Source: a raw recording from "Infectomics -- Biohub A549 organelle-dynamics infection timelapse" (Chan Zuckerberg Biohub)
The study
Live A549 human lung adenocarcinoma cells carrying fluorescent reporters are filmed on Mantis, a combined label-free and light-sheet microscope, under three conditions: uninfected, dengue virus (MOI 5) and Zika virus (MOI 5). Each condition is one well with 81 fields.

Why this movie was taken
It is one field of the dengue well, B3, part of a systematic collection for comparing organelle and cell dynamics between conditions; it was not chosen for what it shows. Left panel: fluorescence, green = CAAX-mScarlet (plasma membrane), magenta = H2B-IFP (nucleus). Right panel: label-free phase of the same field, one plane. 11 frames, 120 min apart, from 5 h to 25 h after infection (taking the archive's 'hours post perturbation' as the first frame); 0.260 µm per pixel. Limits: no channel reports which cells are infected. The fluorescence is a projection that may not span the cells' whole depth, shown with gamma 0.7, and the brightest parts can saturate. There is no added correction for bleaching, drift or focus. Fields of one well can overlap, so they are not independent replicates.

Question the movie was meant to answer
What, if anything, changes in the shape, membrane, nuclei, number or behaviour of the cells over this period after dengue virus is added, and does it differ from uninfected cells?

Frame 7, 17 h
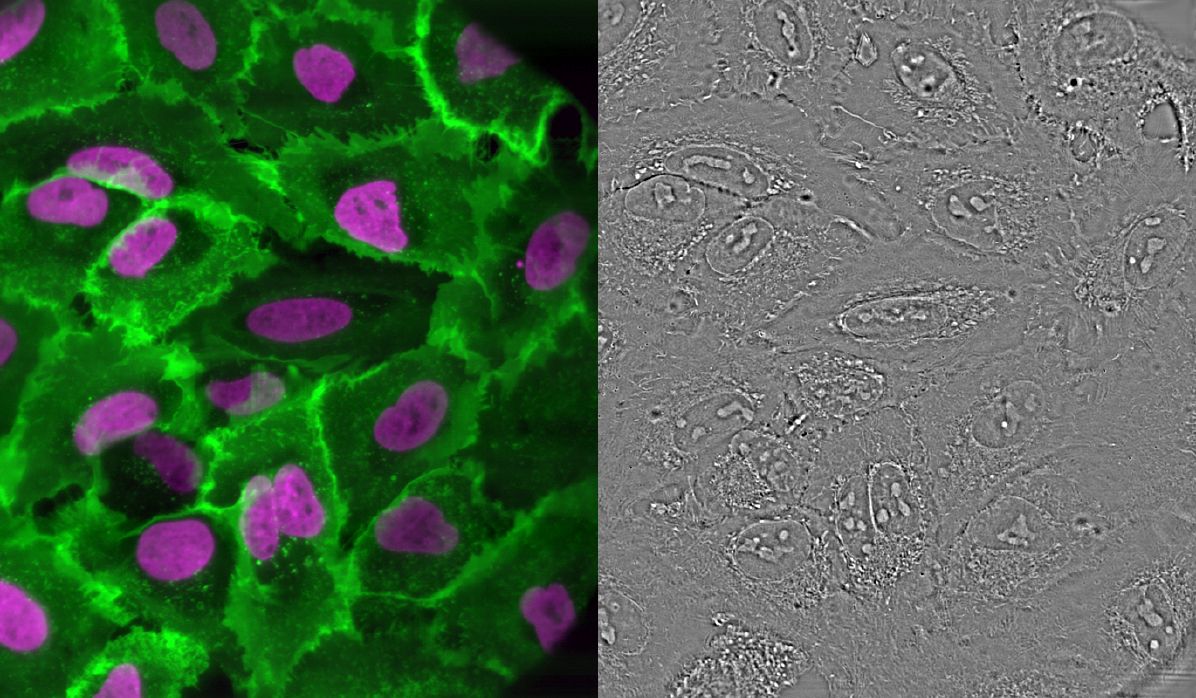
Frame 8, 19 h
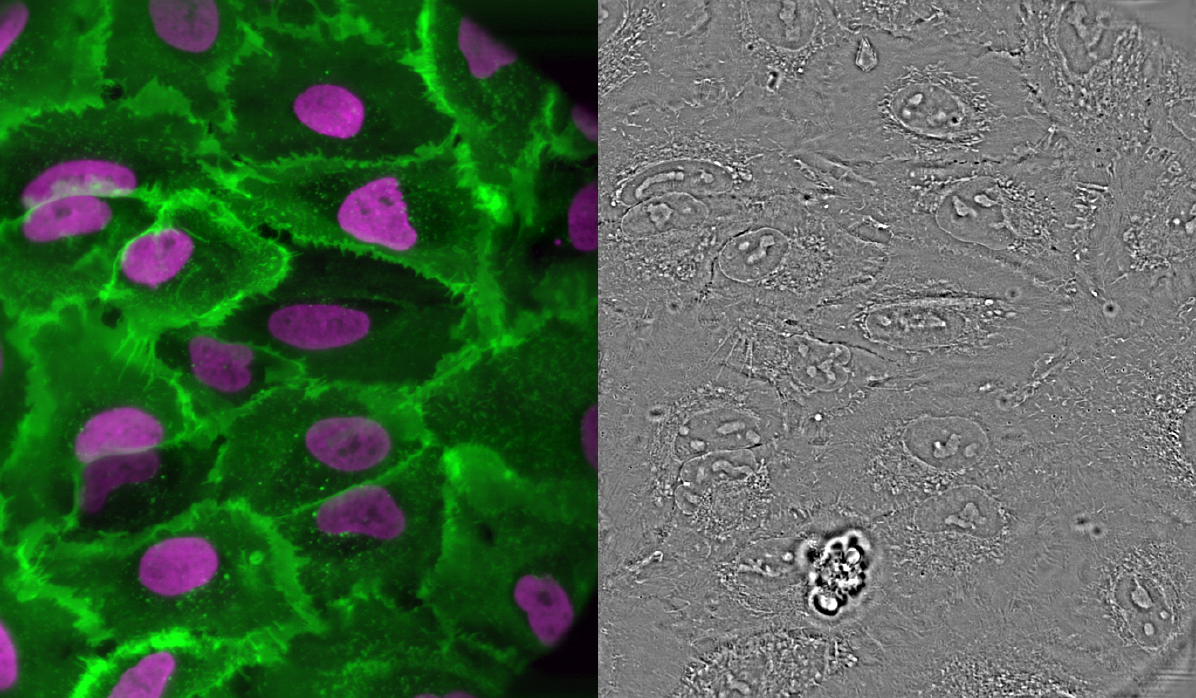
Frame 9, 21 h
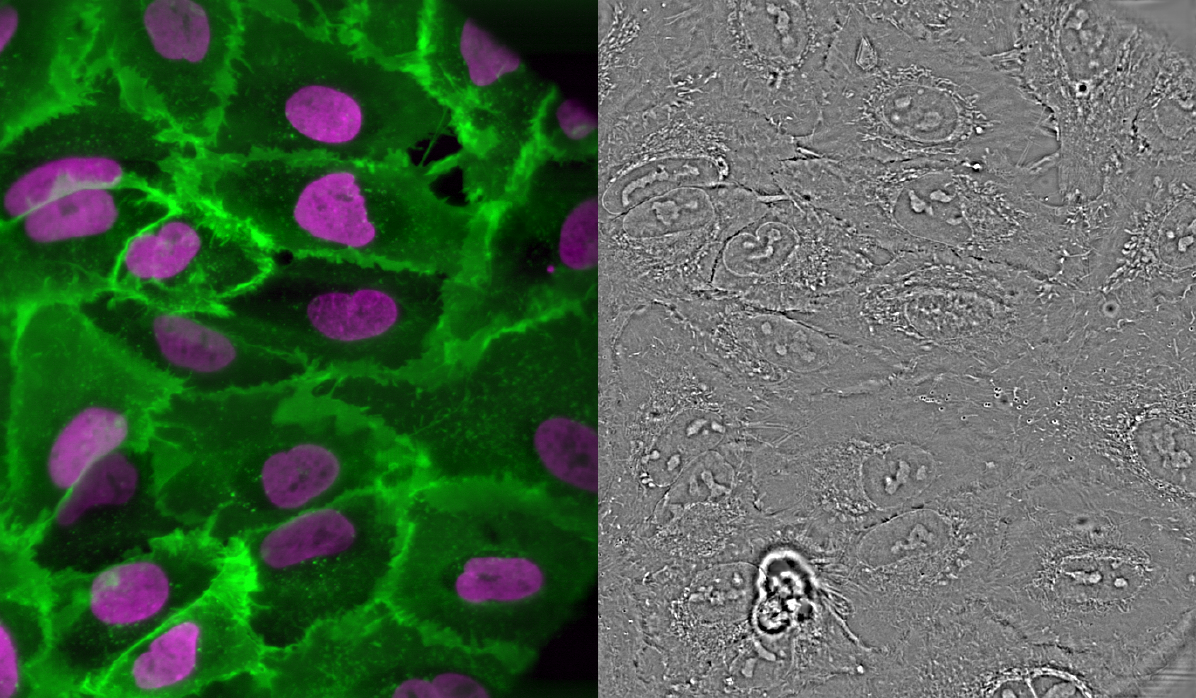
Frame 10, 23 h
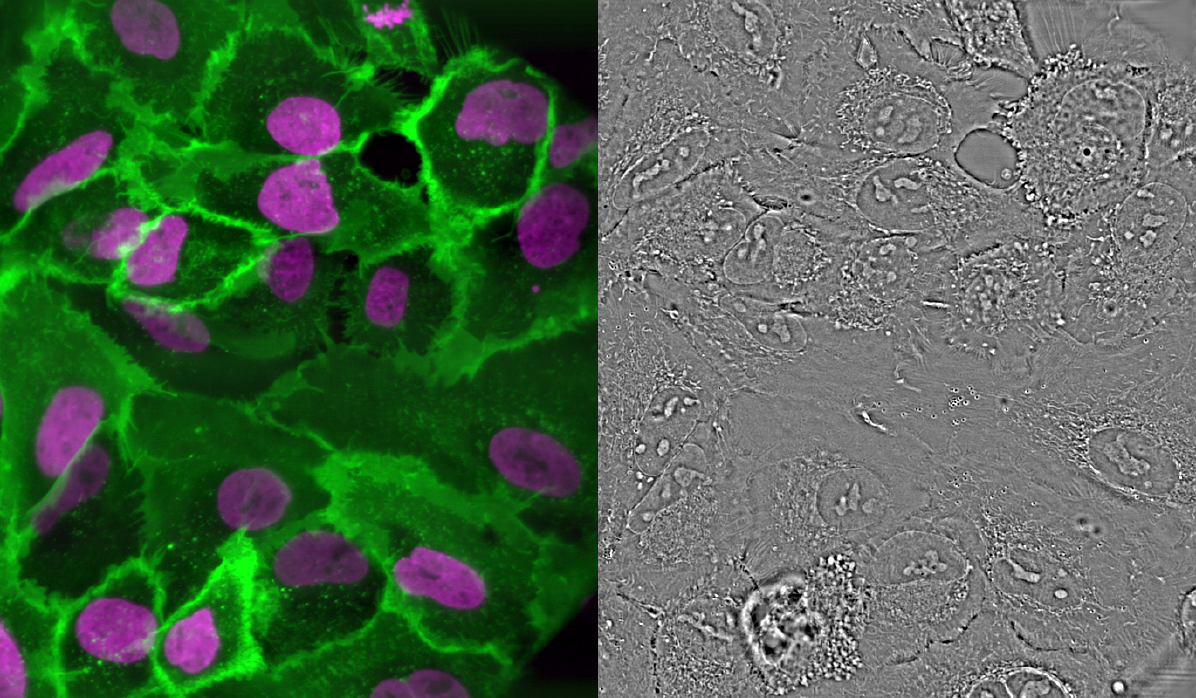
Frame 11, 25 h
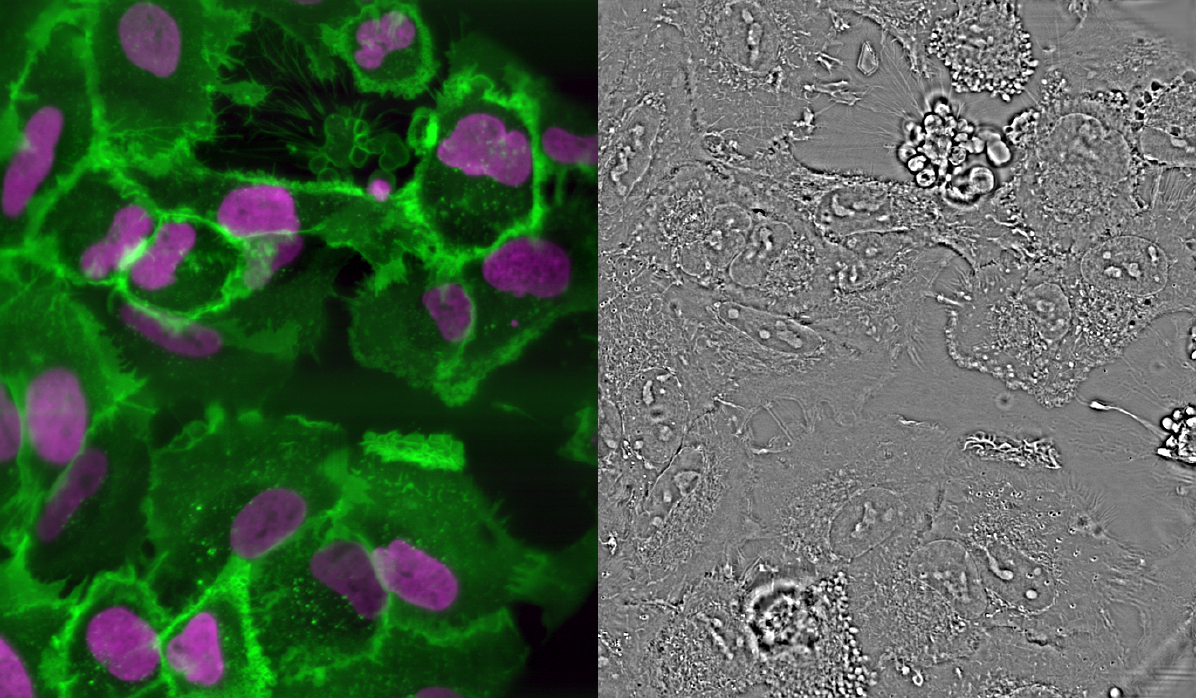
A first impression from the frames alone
Remains of the first probable death round up over a neighbour's nucleus, as if taken into a vacuole. In phase the remains are a loose bunch of blebs at 19 h, then a tighter ring-edged body at 21–25 h. By 23–25 h they lie close to or over the nucleus of the CAAX-rich cell that had extended a ruffled fan toward them. Compaction, transport with living cells and a juxtanuclear position fit engulfment by an epithelial neighbour. Epithelial cells are known to clear apoptotic bodies. Uptake of a dying cell could also transfer virus if it were infected, but that is speculation. The absence of matching H2B is unexplained: it could mean degradation, quenching, or remains above the projected depth.

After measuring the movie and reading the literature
Dead cell rests across neighbours, not shown swallowed
In one event in a dengue-treated well, the remains of a dead cell stayed on the cell sheet for at least six hours while a neighbour moved beneath or against them, but their outline crosses that neighbour's border and nothing shows they were swallowed.

The test that would decide this finding, a section in depth through the remains, cannot be run: the fluorescence is a projection that may miss the upper part of the cells, and phase is one plane. Whether the remains were swallowed is therefore untested. What follows concerns one event.

Between 17 and 19 h a pair of closely apposed nuclei vanishes and a refractile cluster of blebs appears near that place. That the cluster is the dead pair is inferred. It is present in 4 of 4 frames from 19 to 25 h.

It becomes more ring-edged, but it does not shrink: 323, 373, 278 and 342 um2, with hand outlines of 269, 320 and 301 um2 at 21-25 h. It comes to overlap the CAAX-rich cell's nucleus because that cell moves. Relative to that nucleus its position varies by 14.2 um rms, but by only 2.5-5.6 um relative to three other nuclei. I had thought it travelled with the left neighbour in particular; the right-hand nucleus is as steady, so I claim only that it stays with the sheet.

The CAAX-rich cell's border crosses the remains in 3 of 3 frames at 21-25 h, leaving about half of them outside at 23-25 h. The border is nearly straight there, deviating at most 1.95, 0.97 and 2.88 um. Phase and fluorescence agree within 0.5 um at 19-23 h, but their registration could not be verified at 25 h. These results speak against complete enclosure by that cell. Remains stuck on top across a junction fit best (about 65%).

Several measurements point the other way. CAAX around the body is high at 21 h (0.99 percentile), though the neighbour's fan accounts for it. The halo is duller on the side inside the CAAX-rich cell, as partial covering would cause, or overlapping granules. A notch in the nucleus at 25 h is slight. The projection could itself produce both the absent nuclear signal and the absent cup, so neither absence is strong evidence. Other dead remains do show H2B or CAAX, which suggests that this body lies outside the projected depth.

Of 5 other movies, 0 show demonstrable engulfment; 1 of 2 uninfected movies has a persistent body without matching H2B. Remains of this kind thus do not need dengue, but no rate was compared.

No paper accompanies the record. The nearest opened work shows epithelial uptake of extruded cells at multicellular junctions; airway and infected gut epithelia do likewise. Engulfment here would be another instance of a known process. Infection and viral transfer are untested.

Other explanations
1. Partial engulfment by the CAAX-rich neighbour (about 22%). For: fan and ridges beside the remains at 21 h; CAAX ring excess at 21 h at the 0.99 percentile; duller halo on the side inside that cell (95th percentile 49, 59, 51 against 89, 74, 70). Against: the fan lies on one side; no ring excess at 23-25 h; the dull halo can come from granules and nucleus overlapping it.
2. Completed uptake into a perinuclear vacuole of that cell, as first proposed (about 6%). For: nuclear overlap at 23-25 h, and a notched nucleus at 25 h. Against: the body crosses the cell border, no CAAX-lined vacuole, no clear crescent nucleus, no compaction.
3. Uptake by the left neighbour (about 5%). For: within its outline at 19 h. Against: crosses its border by 23 h; its nucleus is no steadier a reference than the right one.
4. Loose debris or display artefact (about 2%). Against: persists over 4 frames in step with the sheet; seen in the overlapping field at 19 h.

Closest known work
Nearest: PMC5158079 (opened at passages): epithelial cells engulf extruded apoptotic cells above multicellular junctions, taking bound bacteria in. Same: remains at a junction of epithelial neighbours. Different: Pseudomonas, MDCK, z-stacks and annexin; uptake was tested there, not here. Nothing established here is new beyond the setting.
PMC10837083 (opened at passages): neonatal gut cells take up Salmonella-infected neighbours with large protrusions. Different: bacteria, gut, electron microscopy.
PMC7448217 (opened at passages): airway epithelial cells engulf apoptotic cells; no virus.
PMC5712531 (opened at passages): review of non-professional phagocytes, including airway epithelium.
PMC10907354 (opened at passages): entosis review; crescent host nucleus and large vacuole as marks.
PMC12282190 (abstract opening only): apoptotic bodies transmitting African swine fever virus in macrophages.

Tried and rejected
My first reading, that the remains travel specifically with the left neighbour, was dropped: the right-hand nucleus is as steady a reference (2.5 um rms over 3 frames against 3.2 over 4). Automatic outlines are ragged at 23-25 h, so hand outlines were added. The 21 h CAAX ring excess was not taken as a cup because the fan explains it. The refractile-body survey misses this body at 23 h and also picks up living cells, so it was not used to compare death rates. The shrinkage of the uninfected body from 189 to 96 um2 is not used as a measure of compaction, since its focus may have changed. Nucleolus-based registration works in most frames but fails at 25 h.

